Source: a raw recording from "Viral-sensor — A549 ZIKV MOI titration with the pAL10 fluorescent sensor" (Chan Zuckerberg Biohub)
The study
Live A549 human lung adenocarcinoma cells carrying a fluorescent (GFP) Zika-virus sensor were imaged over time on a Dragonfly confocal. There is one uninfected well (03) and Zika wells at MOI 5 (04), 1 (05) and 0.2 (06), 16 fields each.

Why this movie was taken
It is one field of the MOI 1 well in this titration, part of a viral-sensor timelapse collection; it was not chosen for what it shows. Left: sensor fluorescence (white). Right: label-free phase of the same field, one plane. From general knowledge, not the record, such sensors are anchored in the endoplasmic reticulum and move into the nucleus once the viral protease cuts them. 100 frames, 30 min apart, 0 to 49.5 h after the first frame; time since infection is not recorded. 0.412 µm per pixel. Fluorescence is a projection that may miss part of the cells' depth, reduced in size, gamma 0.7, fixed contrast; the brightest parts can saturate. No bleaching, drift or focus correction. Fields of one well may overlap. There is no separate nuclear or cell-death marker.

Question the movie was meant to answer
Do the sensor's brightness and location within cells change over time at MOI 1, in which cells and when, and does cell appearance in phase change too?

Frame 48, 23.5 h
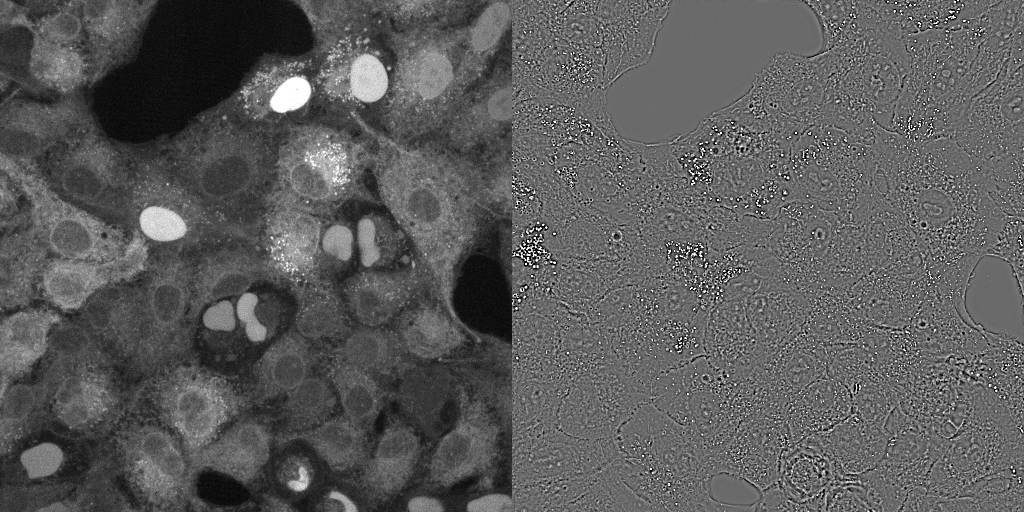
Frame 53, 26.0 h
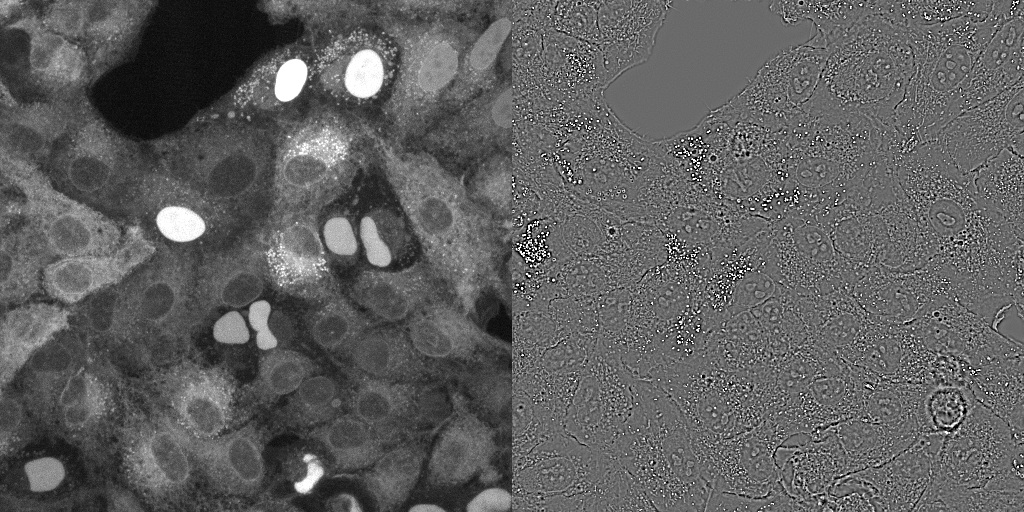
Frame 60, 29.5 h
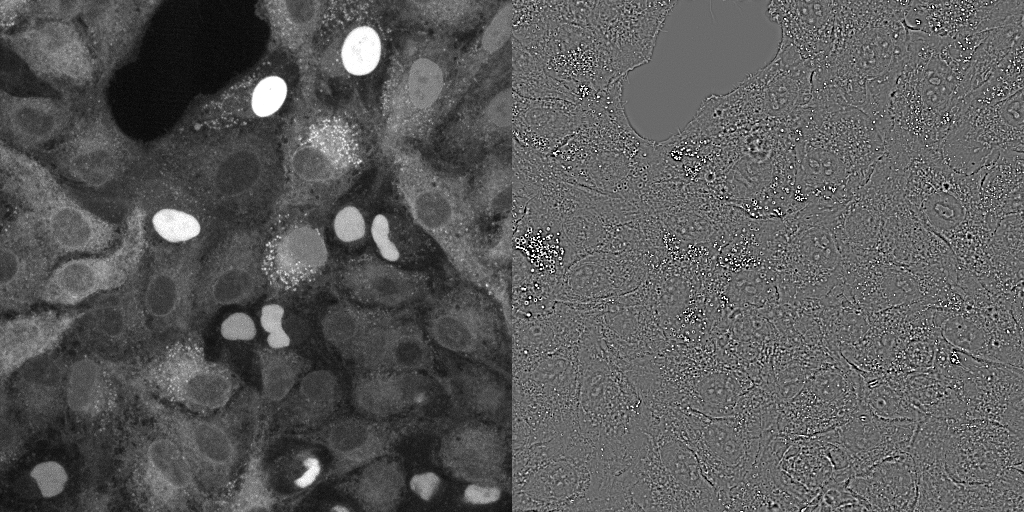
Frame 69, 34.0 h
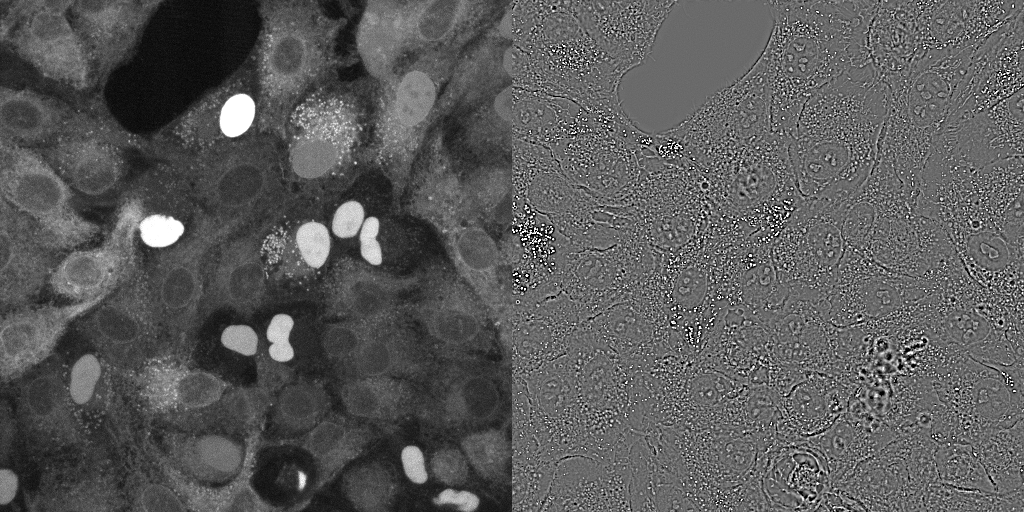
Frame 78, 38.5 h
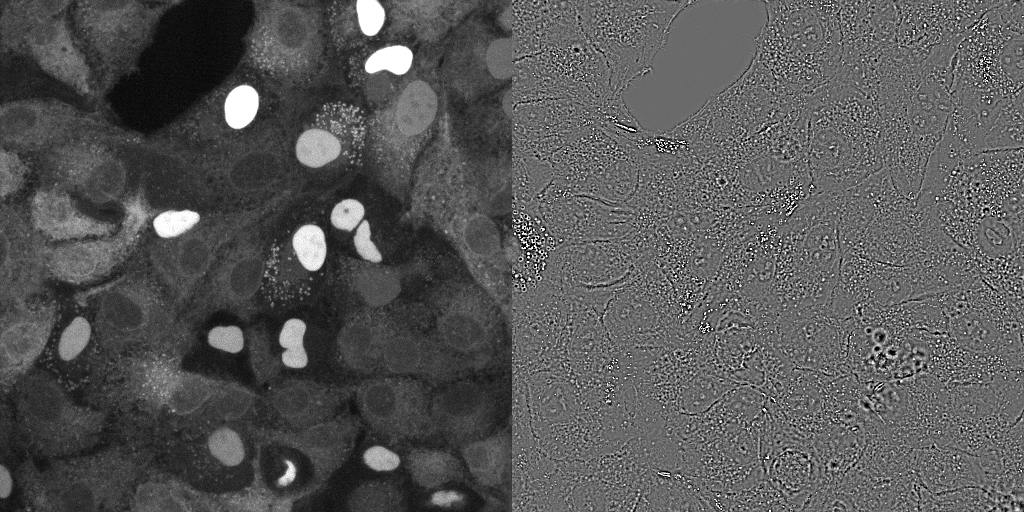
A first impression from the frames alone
After a switched cell divides, one daughter nucleus is bent around a smooth dim GFP-containing disc while the other is much less deformed. Seen: in two separate post-division pairs, one nucleus becomes elongated or bean-shaped against a round body that is dimmer than the nucleus but brighter than the surrounding depleted cytoplasm. The disc is present within about 1 h of GFP refilling the nuclei and lasts for hours. Established: flavivirus replication compartments form next to the nucleus. Inference: a pre-existing compartment may survive mitosis and be inherited mainly by one daughter. The disc could instead be a second, import-poor nucleus or a remodelled ER mass. Asymmetric inheritance would give sisters different viral loads.

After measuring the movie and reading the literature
Sister nuclei bend unequally after infected cells divide
In two of four divisions of Zika-infected cells that had already switched on the sensor, one daughter's nucleus was measurably more bent around a dim round body than its sister's; the mother already had such a body in both, but whether it was handed to that daughter is untested.

What could not be tested comes first. Nothing here marks virus, ER or DNA, so neither the identity of the disc nor viral load is measured. No disc could be followed through anaphase at 30-min sampling. The one brightness test meant to show a disc beside only one sister failed (pair 1, 77 vs 71; pair 2, 104 vs 114 and 89 vs 94, bent vs round). Inheritance is therefore a lead.

What is seen: in both named pairs one sister nucleus is more bent. Pair 1 at f58, solidity 0.887 against 0.972; pair 2 at f82, 0.926 against 0.968. Going back, both mothers already had a granular juxtanuclear body: pair 1 at f36-42, pair 2 at f62-67. In pair 2 a round zone is still visible at f68, is lost at f69, and at f70, as GFP refills the nuclei, the lower one is already a crescent.

Four divisions of switched cells were found, not a census. Unequal bending by solidity: 2 of 4. A third, in another MOI 1 field, looks unequal in the disc by eye, but the nucleus is elongated rather than indented (0.967). The fourth, at MOI 5, shows no difference (0.973 vs 0.969). The disc is not exclusive: pair 1's round sister has a dim patch early and pair 2's gains a small body late.

Two divisions before the switch also count. At MOI 5 both daughters became bent around bodies. In pair 3 of this movie both had a dim body and one was bent (0.850 vs 0.969), with no disc seen in the mother. Unequal bending can thus arise without a visible disc to inherit. Undivided MOI 5 cells bend too; one uninfected movie showed none by eye.

Display and projection: they would not by themselves make a bent outline that lasts for hours in consecutive frames. But a projection that misses depth can hide a body above or below the rounder sister's nucleus, and rounding can hide it in mitosis. So apparent absence in a sister, or apparent loss at mitosis, could be produced by the imaging. Saturation affects pair 2's nuclear brightness, not its shape.

Inheritance (about 40%) and unequal re-formation (about 40%) are level; similar bodies with unequal shape (about 15%) remain. Pair 1 may be binucleate: both nuclei fragment between f88 and f89.

The nearest paper opened shows an aggresome-like one-sided Zika compartment in A549; aggresomes are known to pass to one daughter. What is left as new is small: unequal sister bending in 2 of 4 switched divisions. A live NS3 or ER marker with a DNA marker through anaphase would decide.

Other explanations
1) Dispersal at mitosis, then unequal re-formation or growth in each daughter (about 40%): for, nothing resolvable at f69 or in field_0_5_003000 f70-71; pair 3 (f44 solidity 0.850 vs 0.969) and the MOI 5 f26-34 division make bodies afterwards; late body in pair 2's sister. Against, crescent and disc at first refilling in pair 2.
2) Similar bodies, unequal nuclear shape from position, crowding or a body hidden above/below the nucleus (about 15%): for, pair 3's round sister has a dim body; flank test shows no sister difference. Against, by eye the field_0_5_003000 upper sister has none.
3) Pair 1 only: cytokinesis failure, one binucleate cell with one body (about 25% for that pair): both nuclei fragment between f88 and f89. Against, dark band and phase line between nuclei at f46-54.
4) Second import-poor nucleus or micronucleus (under 5%): body is granular and precedes division. No DNA stain to test it.
5) Ordinary Golgi/centrosome dent (about 5%): not seen by eye in one uninfected movie; not measured.

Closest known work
Nearest: PMC13288479 (passages opened): ZIKV/WNV replication vesicles in A549 cluster on one side of the nucleus at the MTOC as an aggresome-like, vimentin-caged mass; same cell line and probably same body; inheritance through division not found in the passages read.
PMC1750924 (passages opened): polyglutamine aggresomes stay with one spindle pole and enter one daughter, by live imaging; no virus.
PMC8699624 (passages opened): toroidal ZIKV compartment with the centrosome in its core; few infected mitoses, normal spindles and cytokinesis.
PMC10754076 (passages opened): live ZIKV compartments grow, merge and converge by the nucleus; their division rarely recorded.
PMC13517270 (passages opened): NS3 drives a similar juxtanuclear body.
PMC5180086, PMC3447744 (abstracts/openings only): ZIKV mitotic abnormalities; HCMV kidney-shaped nucleus.
What is left as new: only that sister nuclei of a Zika-infected cell can bend unequally after division, 2 of 4 switched divisions; inheritance is a lead.

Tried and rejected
Against my reading: (a) flank-sector test failed to separate sisters. (b) field_0_5_003000 pair: lower sister f74 0.967 (eccentricity 0.88, elongated not indented), upper f78 0.976, f80 0.969; not the same frame, lower sister not segmented at f78-80. (c) field_0_4_000002 pair: f62 0.948 vs 0.959, f68 0.973 vs 0.969, no difference; the second f65 value appears to be a neighbouring nucleus and is void. (d) pre-switch divisions: 2 of 2 had a body in both daughters; bending unequal in 1 of 2 by solidity (pair 3), both bent in the other by eye.
Failed methods: automated solidity picks up unswitched cytoplasm, uninfected movie included; automated division search missed pair 2 and mostly returned broken tracks, so 4 is not a census. Hits in other3 shown in a check were unswitched or non-dividing. field_0_5_000000 is empty. Disc area before/after division not measured. Uninfected post-division shape not measured.

